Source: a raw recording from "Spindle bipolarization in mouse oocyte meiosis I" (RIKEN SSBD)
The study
Oocytes build spindles without centrosomes. The authors ask how such a spindle gets two poles, and test what kinetochores, including the Ndc80 complex, contribute.

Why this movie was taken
It is one of a set of recordings comparing oocytes in which Zp3-Cre deletes Ndc80 with Ndc80f/f oocytes without Cre, all overexpressing Cyclin B2. This one is a Zp3-Cre oocyte. The record does not say why Cyclin B2 was added. Left panel: EGFP-Map4 (microtubules, green) and H2B-mCherry (chromosomes, magenta), a maximum projection of 11 confocal planes 4 µm apart, so depth is lost. Right panel: transmitted light, middle plane only. Each field is 53 µm wide, 0.119 µm per pixel, and shows only part of the cell. There are 150 frames about 5.06 min apart, 0 to 754.1 min; 24 are missing and black. The stage at time 0 is not recorded. Whole-field jumps are probably re-centring on the chromosomes. Images are smoothed, with fixed contrast for this movie alone, and bleaching is uncorrected. It was not chosen for its content and may be uneventful.

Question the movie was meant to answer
How are microtubules and chromosomes arranged over time in an oocyte with Ndc80 deleted and Cyclin B2 overexpressed?

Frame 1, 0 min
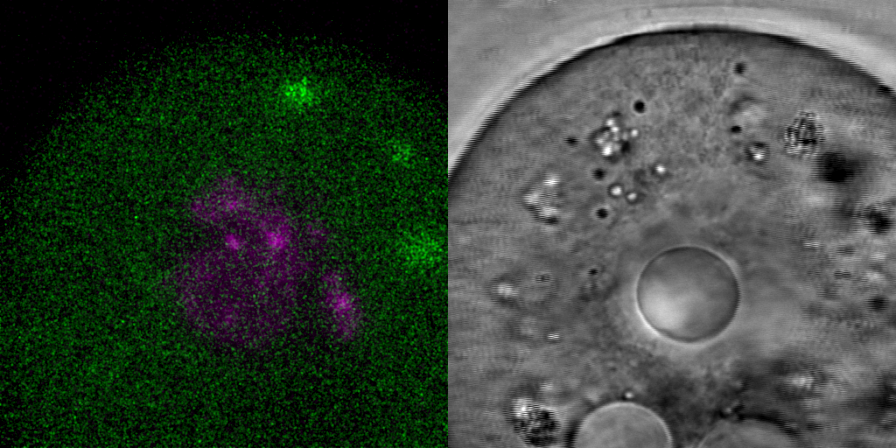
This is a mouse oocyte in or about to enter meiosis I, seen through part of its cytoplasm, with the cell edge and zona in view. It has no centrioles. Instead, acentriolar microtubule-organising centres (MTOCs) and chromatin-driven nucleation normally supply microtubules after nuclear envelope breakdown; motors and crosslinkers then sort them from a ball into a bipolar spindle. Ndc80 is the kinetochore's main microtubule-binding complex. Zp3-Cre deletes its gene in growing oocytes, so this recording asks how microtubules and chromosomes arrange without it while Cyclin B2, a Cdk1 activator, is overexpressed.

No spindle exists yet. H2B-mCherry marks loose chromatin patches with a few brighter clumps, likely condensing bivalents or chromocentres, spread across roughly 20 µm. A fainter round H2B area coincides with a smooth sphere about 12 µm wide in transmitted light, most likely the nucleolus. EGFP-Map4 is diffuse, with three brighter foci away from the chromatin, probably cytoplasmic MTOCs with short microtubules, and none is gathered around the chromosomes.

This fits a germinal vesicle near breakdown. I cannot trace a nuclear envelope, nor see Map4 clearly excluded from a nucleus, so whether breakdown has begun is uncertain.

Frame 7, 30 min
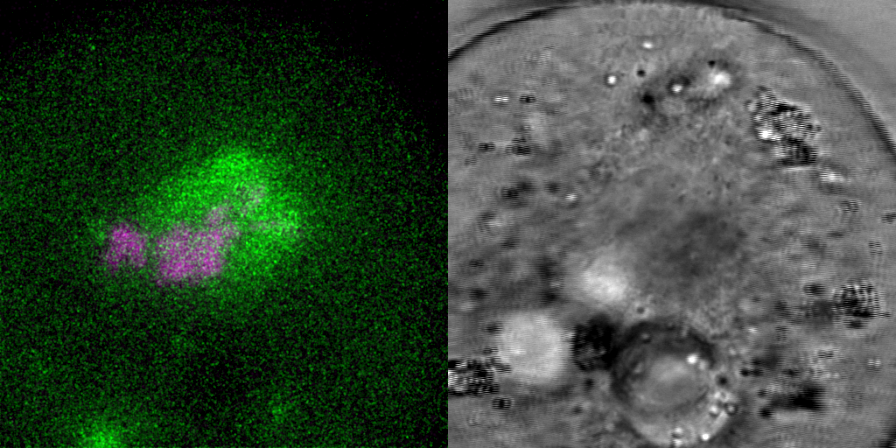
The oocyte has entered meiosis I and begun building a microtubule mass around its chromosomes, mostly on one side. The nucleolus persists at 10 min, looking smaller, and is gone by 15 min. Over that step the chromatin gathers into one compact clump about 10 µm wide, so nuclear envelope breakdown probably occurred around then or slightly earlier, driven by rising Cdk1 activity.

The EGFP-Map4 foci near the nucleus close in on the chromatin by 10 min, supporting their identity as MTOCs, then spread into a cap of microtubules that brightens through 30 min. Another focus remains far off in the cytoplasm. MTOC nucleation, probably boosted by chromatin-derived Ran-GTP, could feed this growth.

From 20 min some chromosomes separate from the clump. By 30 min one cluster lies outside the main Map4 mass, most sit at its edge, and a few are within it. Uneven microtubule pushing or motor forces could do this; whether Ndc80 loss contributes cannot be judged here. No poles are evident.

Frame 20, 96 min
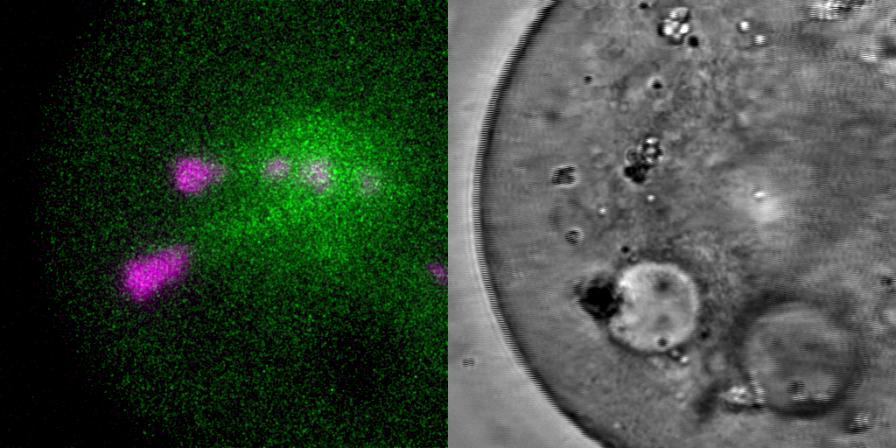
The oocyte is losing its chromosomes from the microtubule mass, while that mass takes in another MTOC. At 40 min the EGFP-Map4 mass is compact, with most chromosomes in a chain off one side. By 96 min two large H2B clusters have separated, about 12 µm apart, and moved toward the nearby cortex. A small piece, visible beyond the opposite side from 51 min, lies still farther away, and three small groups overlap the mass.

The distant cytoplasmic Map4 focus does not simply fade: from 56 to 71 min it closes from about 29 to 11 µm from the centre of the mass and merges with its edge, roughly 1 µm/min. That speed and direction fit dynein hauling an MTOC in along microtubules, so the mass probably grows partly by recruiting cytoplasmic MTOCs. Afterwards the microtubules spread into a broader, fainter cloud with no clear poles; bleaching could explain dimming, but not spreading.

The chromosomes become more compact, consistent with continued condensation. Without Ndc80, kinetochores should hold microtubules poorly, so pushing on chromosome arms, probably by chromokinesins, may go unopposed. Flow in the cytoplasm is an alternative. The outlying clusters gather no bright Map4 shell, so their chromatin is not visibly building separate spindles.

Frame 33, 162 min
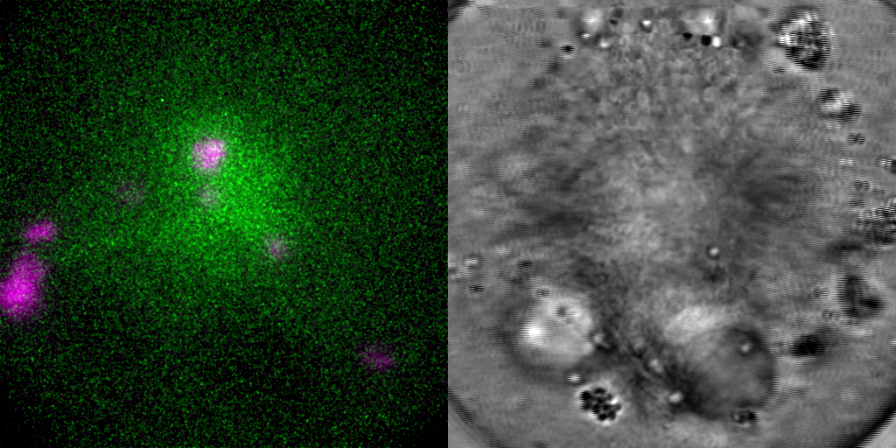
The oocyte's chromosomes remain scattered, and they exchange places between microtubule territory and cortex. A small group at the cloud's edge at 106 min lies against the large cortical cluster by 121 min and is probably the separate piece beside it from 137 min. In the other direction, the bright upper cluster lies at the edge of the EGFP-Map4 cloud at 142 min and overlaps it by 162 min, shifting about 10 µm relative to a small group inside. That is about 0.5 µm/min, compatible with transport along microtubules by dynein or by side-on motor contacts that do not need Ndc80; cytoplasmic flow or the oocyte rolling are alternatives. Because depth is lost, overlap does not prove attachment.

The large cluster near the cortex almost disappears at 142 min and is back at 162 min, while the transmitted-light view changes to another level of the cell, so it most likely left the imaged depth rather than decondensing. The small far piece remains isolated.

The Map4 cloud is broadly wedge-shaped at 162 min, with no poles or plate. Lack of poles is not yet abnormal: a Cre-negative oocyte, also overexpressing Cyclin B2, still has a round microtubule ball at this time. What differs is that its chromosomes stay on the ball, whereas here they lie far from the cloud.

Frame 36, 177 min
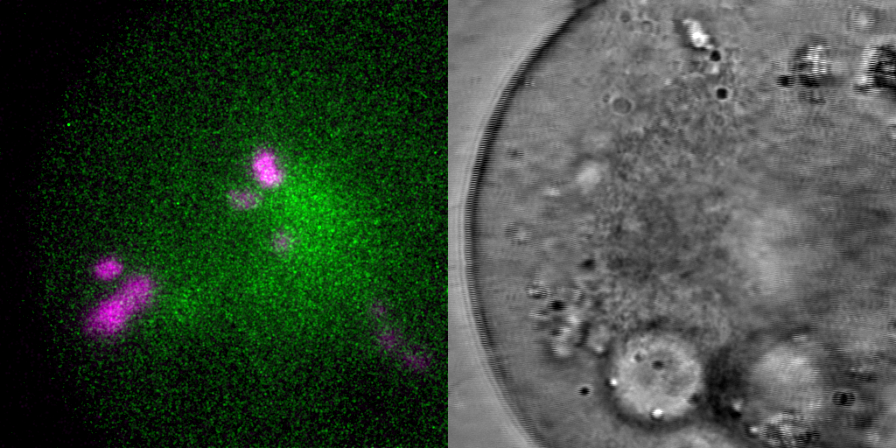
The oocyte's microtubules still fail to gather the chromosomes. The brightest H2B cluster, which lay within the EGFP-Map4 cloud at 162 min, is at the cloud's margin by 177 min, mainly after 172 min. So the apparent re-entry noted earlier did not last, or was only overlap in projection.

Most other movement is probably shared by the whole view: chromosomes, cloud and cell edge shift together, and the transmitted-light level keeps changing. The large cortical cluster vanishes at 167 min and returns, again best explained by leaving the imaged volume.

The distant chromatin now appears as a short chain of small pieces, perhaps individual bivalents, though I cannot tell whether they separated or came into view. The cloud stays broad, with no poles or plate. Microtubules thus persist, but without Ndc80 end-on kinetochore attachments probably cannot hold chromosomes to them. Excess Cyclin B2 alone is a poor explanation, because the Cre-negative oocyte with the same overexpression keeps its chromosomes on its microtubule ball at this time; one oocyte of each kind cannot settle it.

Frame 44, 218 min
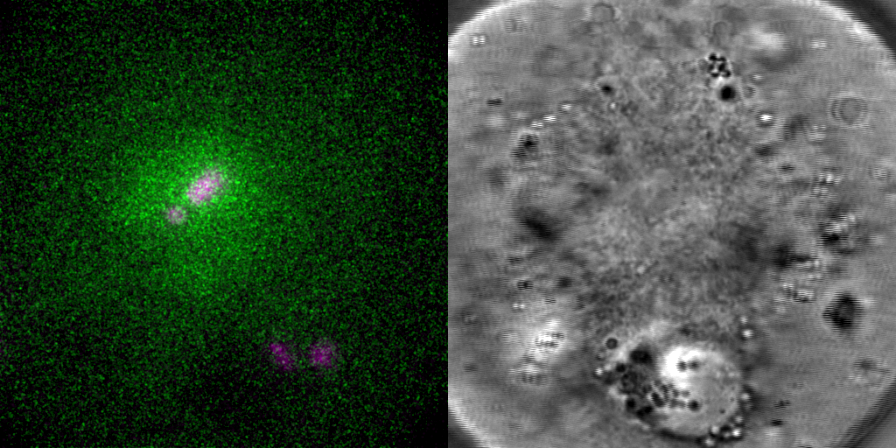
The oocyte's brightest chromosome cluster now lies within the densest microtubules, although there is still no bipolar spindle. That cluster stays at the margin of the EGFP-Map4 cloud through 197 min, overlaps it at 202 min, and by 218 min sits inside a slightly brighter, more compact core. Its distance from the small group inside falls from about 9 to 5 µm, almost entirely between 197 and 202 min. Minus-end-directed transport or bundling could draw chromosomes inward without Ndc80, and chromatin might promote nearby microtubule growth. However, the oocyte's imaged level and orientation also change then, so foreshortening could produce much of both effects.

Chromosomes elsewhere remain scattered. The two cortical clusters move from roughly 5 to 9 µm apart between 177 and 197 min; the larger is missing at 202 min, both are visible at 207 min, and neither is clearly in view at 218 min, probably because of depth and field position. The distant pieces stay isolated. No poles or plate accompany the denser core, so local gathering has not become spindle bipolarization.

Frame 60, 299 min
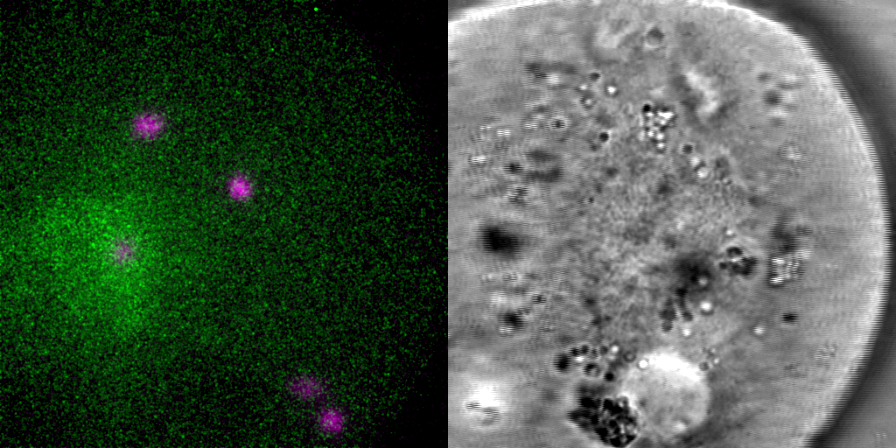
The oocyte is again losing chromosomes from its microtubule mass, this time as two successive departures. The bright cluster gives off a smaller group by 228 min, making three groups inside the EGFP-Map4 cloud. That group then moves steadily out, from about 4 µm from the brightest group at 233 min to 7 µm at 248 min and 15 µm at 263 min, ending clear of the cloud. A second group is at the margin by 283 min and outside by 288 min; its distance from the one remaining group grows from about 6 to 15 µm between 278 and 299 min. A third small group lies at the opposite margin at 283 min and then leaves view.

Departures at roughly 0.3–0.5 µm/min fit chromokinesin pushing or plus-end transport with little kinetochore hold, consistent with Ndc80 loss. Rotation and cytoplasmic flow remain alternatives, but groups leaving at different times and in different directions fit them less well.

The cloud lengthens to about 20 µm at 258 min, then becomes broad again, without focused poles. A Cre-negative, Cyclin B2-overexpressing oocyte is by now elongating into a bipolar spindle with its chromosomes aboard, so this oocyte has begun to diverge in spindle shape too.

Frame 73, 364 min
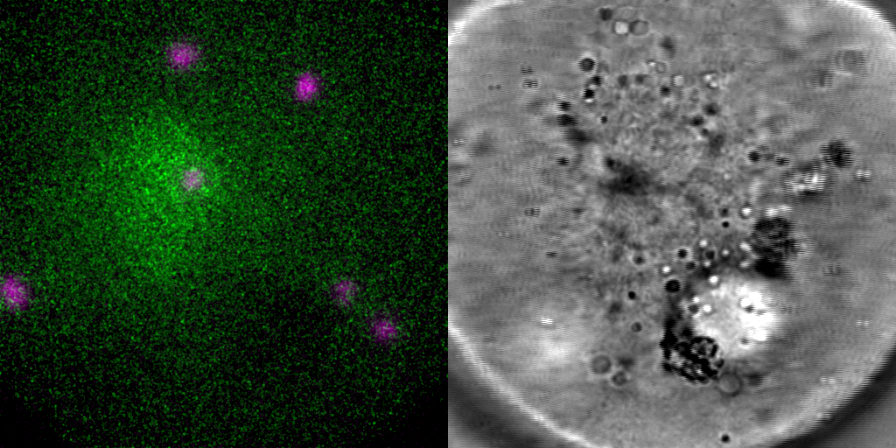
The oocyte settles into a stalled arrangement, with a broad microtubule mass holding one chromosome group while the rest stay scattered. That group remains within the EGFP-Map4 cloud but off-centre. One neighbouring group swings from about 18 µm away at 309 min to 10 µm, at the cloud's margin, at 334 min, then back to 15 µm. The cell's orientation and imaged level also change, so this need not be transport, and the approach is not lasting capture.

The cloud is longest, about 20 by 14 µm, at 334–344 min and measures about 17 by 13 µm at 364 min, without tapered poles or a plate. A Cre-negative oocyte with the same Cyclin B2 overexpression has by then built a spindle about twice as long as wide, with chromosomes in a band across its middle. Microtubules can therefore accumulate here without being sorted, probably because Ndc80-less kinetochores give neither a firm hold nor the anchorage that could help sort them.

About 5.8 h after probable envelope breakdown, chromosomes remain compact and no polar body is visible, consistent with persistent Cdk1 activity. Ndc80 loss is expected to weaken the spindle checkpoint, so extra Cyclin B2 may be prolonging this state.

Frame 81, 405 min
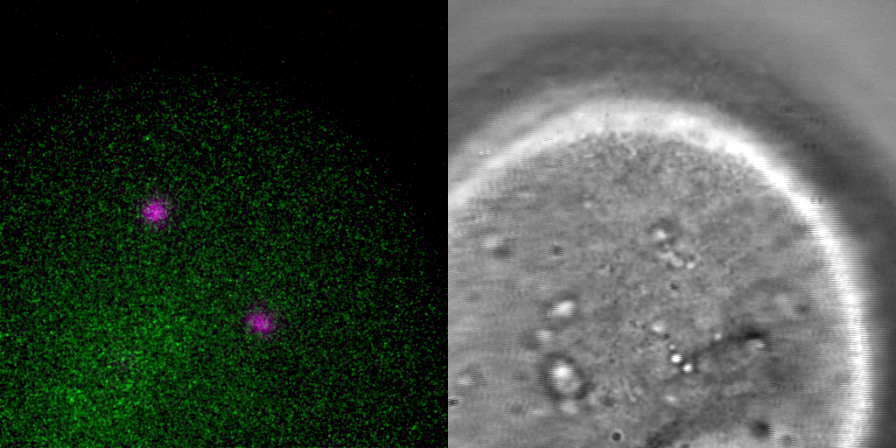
The oocyte stays stalled: one chromosome group remains within the broad EGFP-Map4 cloud through 395 min, while the others are still scattered, with no poles, plate or polar body visible. The two neighbouring groups stay roughly 15 to 19 µm from the group in the cloud and swing around it together. Most of this motion is therefore probably rotation of the oocyte or its cytoplasm rather than transport of individual chromosomes. The more distant pair turns too, and its spacing falls from about 6 to 2 µm and then returns to about 5 µm by 395 min, which fits tilt better than the two joining.

The group in the cloud almost disappears by 405 min, and the cloud dims. The imaged level has shifted to smooth cytoplasm near the cell edge, so both have probably slipped out of depth, rather than the microtubules disassembling.

The cloud briefly extends toward an outlying group at 369 min, but I see no capture. The large sphere among the organelles is probably a vacuole, not a re-formed nucleus, because it contains no H2B signal and the chromosomes stay compact elsewhere.

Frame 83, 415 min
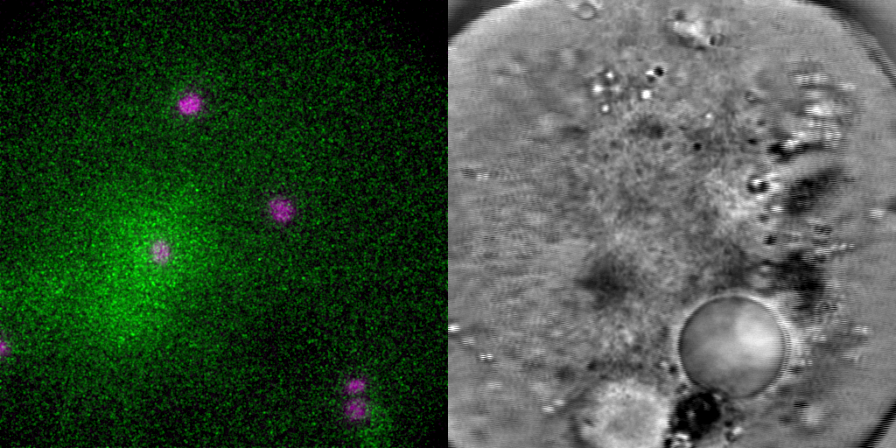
The oocyte's microtubule mass is still there, and so is the chromosome group inside it: both return to view as the imaged level moves back among the organelles and vacuole. This supports the earlier reading that they slipped out of depth at 405 min rather than disassembling. The two neighbouring groups lie about 15 and 18 µm from the group in the cloud and about 17 µm from each other, little changed from before, so the chromosomes have probably shifted together with the oocyte rather than been transported individually.

The EGFP-Map4 cloud stays broad and irregular, brightest beside its single chromosome group and trailing away on one side, with no focused poles or plate. The distant pair is about 3 µm apart, perhaps through tilt. A faint Map4 patch lies next to it, possibly an MTOC or a little local nucleation near chromatin, but one frame cannot show attachment. Another H2B piece appears at the field edge, probably through re-centring.

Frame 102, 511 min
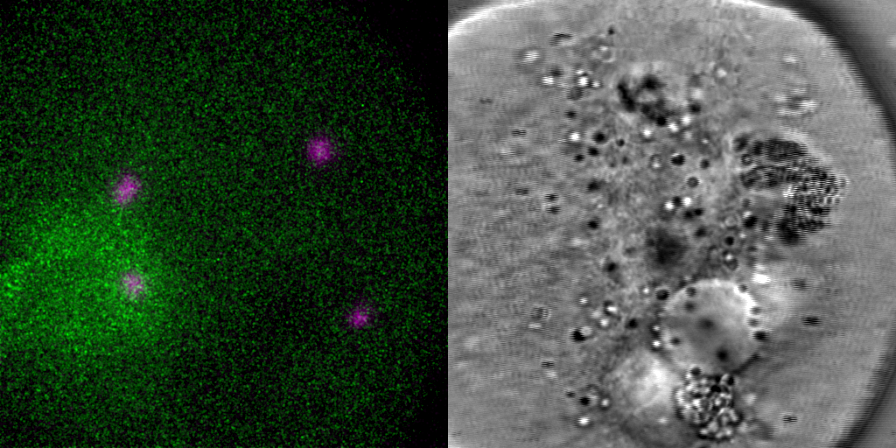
The oocyte's microtubules now seem to draw one outlying chromosome group toward the main mass, while another moves away. At 430 min an EGFP-Map4 patch sits beside the upper group, and by 445 min a thin Map4 strand joins it to the cloud. The gap between that group and the one in the cloud then shortens from about 18 to 13 µm by 466 min, and more slowly to 11 µm. Dynein-like transport or lateral attachment could do this without Ndc80.

Over the same 21 min the other neighbouring group moves from about 17 to 24 µm away, toward the cortex, then settles near 27 µm. The vacuole shifts little meanwhile, so whole-cell rotation explains this less well than the earlier swings, though motion in depth remains possible.

The Map4 patch near the distant pair persists through 445 min, supporting a real MTOC or local nucleation there. One of the pair is later lost from view. The main cloud, now partly beyond the field, still has no poles or plate.

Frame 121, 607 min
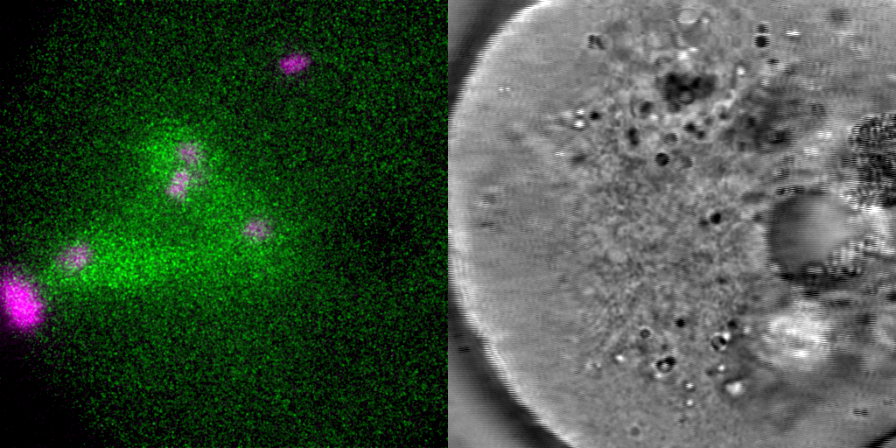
The oocyte's microtubules have drawn together from a diffuse cloud into a three-armed mass, but they still form no bipolar spindle. An EGFP-Map4 band is distinct by 557 min, and by 607 min it reaches about 22 µm to a chromosome group at its end, with others near the remaining corners. Bundling by crosslinkers and motors could produce these arms without Ndc80, but the chromosomes sit around the periphery instead of forming a plate. Dense Map4 around the upper group at 557–577 min suggests local nucleation near chromatin or bundle convergence.

More chromatin is now visible with the mass: three groups by 541 min and four by 577 min. The field shifts, so many may simply have come into view, and the earlier impression of one retained group was partly a field limit. One outlying group nears the mass, from about 27 to 15 µm from the right-hand arm by 577 min, but is about 20 µm away again at 607 min, so it is not captured.

A large, bright H2B mass at the cell margin carries at least as much signal as the larger cortical cluster did early on, so it is probably the missing cortical chromosomes gathered together. Polar-body chromatin is possible, but no polar body is clearly outlined.

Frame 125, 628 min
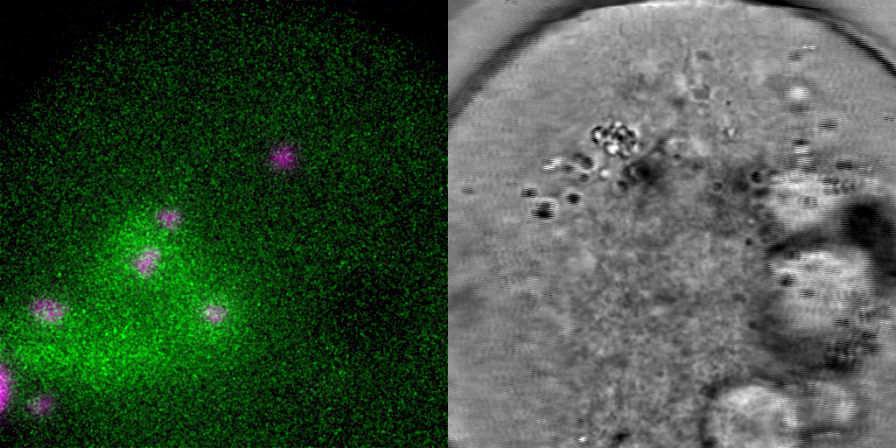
The oocyte first tightens the lower band of its three-armed microtubule mass, then lets it splay, without sorting it into two poles. At 612–622 min the EGFP-Map4 band is at its densest and narrowest so far, about 6 µm across its core. By 628 min, in a single step, it is broader and less sharp. The imaged level also changes at that step, so tilt could account for part of the splaying.

The chromosome group at the band's cortical end leaves its flank before this: the group lies alongside the band at 607 min, about 2 µm off at 617 min, 4 µm at 622 min and 5 µm at 628 min. A gradual drift while the band is still sharp suggests loss of lateral contact rather than a result of the splaying, though structures that only overlapped in depth could also part this way.

The upper two chromosome groups move apart, from about 4 to 6 µm. Tilt or sliding along microtubules is more likely than anaphase, since no bipolar spindle precedes this and the other groups show no coordinated segregation.

The isolated group stays well clear of the mass. A faint H2B piece beside the bright cortical mass at 628 min probably entered view by re-centring. Chromosomes remain compact, giving no sign of meiotic exit.

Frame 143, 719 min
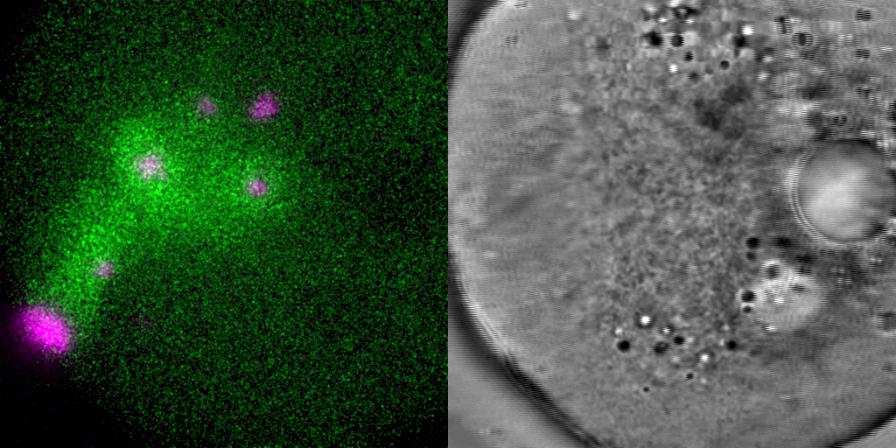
The oocyte's microtubules regroup into a thick bundle, expelling one chromosome group and then drawing others in, so the loosening seen at 628 min did not last. The outer member of the former upper pair leaves first: it is about 6 µm from its partner at 628 min, 12 µm at 648 min and roughly 20 µm by 658 min, and stays out. At 648–653 min an EGFP-Map4 streak points from the mass toward it, as plus-end-directed pushing would predict. The partner resolves into smaller pieces.

The left-hand group is at or beyond the field edge from 632 to 668 min. It is about 20 µm from the far-arm group when it returns at 673 min, closes to 13 µm by 688 min, then joins the bundle's head with one piece of that partner; another piece is left 7 to 10 µm away. The isolated group also closes in after 688 min, from about 20 to 9 µm from the far arm. The vacuole shifts little meanwhile, so transport on lateral contacts is plausible without Ndc80, although motion in depth could contribute.

Map4 in the bundle reaches its densest so far near 703 min. By 719 min the bundle runs about 22 µm from this cluster to the large cortical H2B mass, with a broad side arm to another group. Motors may have bundled microtubules between chromatin masses. But with chromosomes at its ends and side and no plate, this is not a normal bipolar metaphase spindle.

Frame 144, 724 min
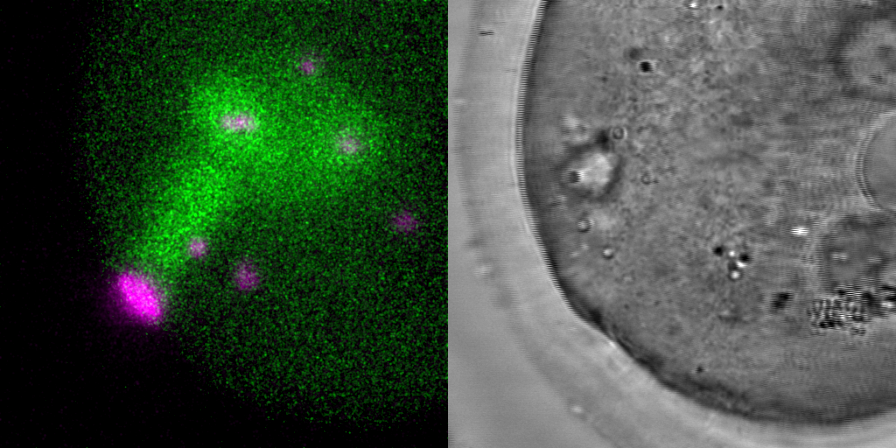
The oocyte keeps the same chromosome-capped microtubule bundle, and little rearranges in these five minutes. The cortical H2B mass, the cluster at the bundle's head and the side-arm group shift together with the cell edge, probably through re-centring. Mass and head stay 23–24 µm apart, and head and side arm about 13 µm, so this is not transport.

EGFP-Map4 is brighter and better defined along the bundle and around its head. Tighter crosslinking is possible, but the imaged level has changed: one outlying chromosome group is lost from view, one appears farther away, and another near the bundle becomes clearer. The outer chromosomes therefore still escape the bundle, and the recent approach of the isolated group cannot be followed further.

The cortical mass now lies right at the cell margin with the bundle ending against it, yet no polar body is outlined. With chromosomes at the ends and sides and no plate, bipolar organisation is still absent.

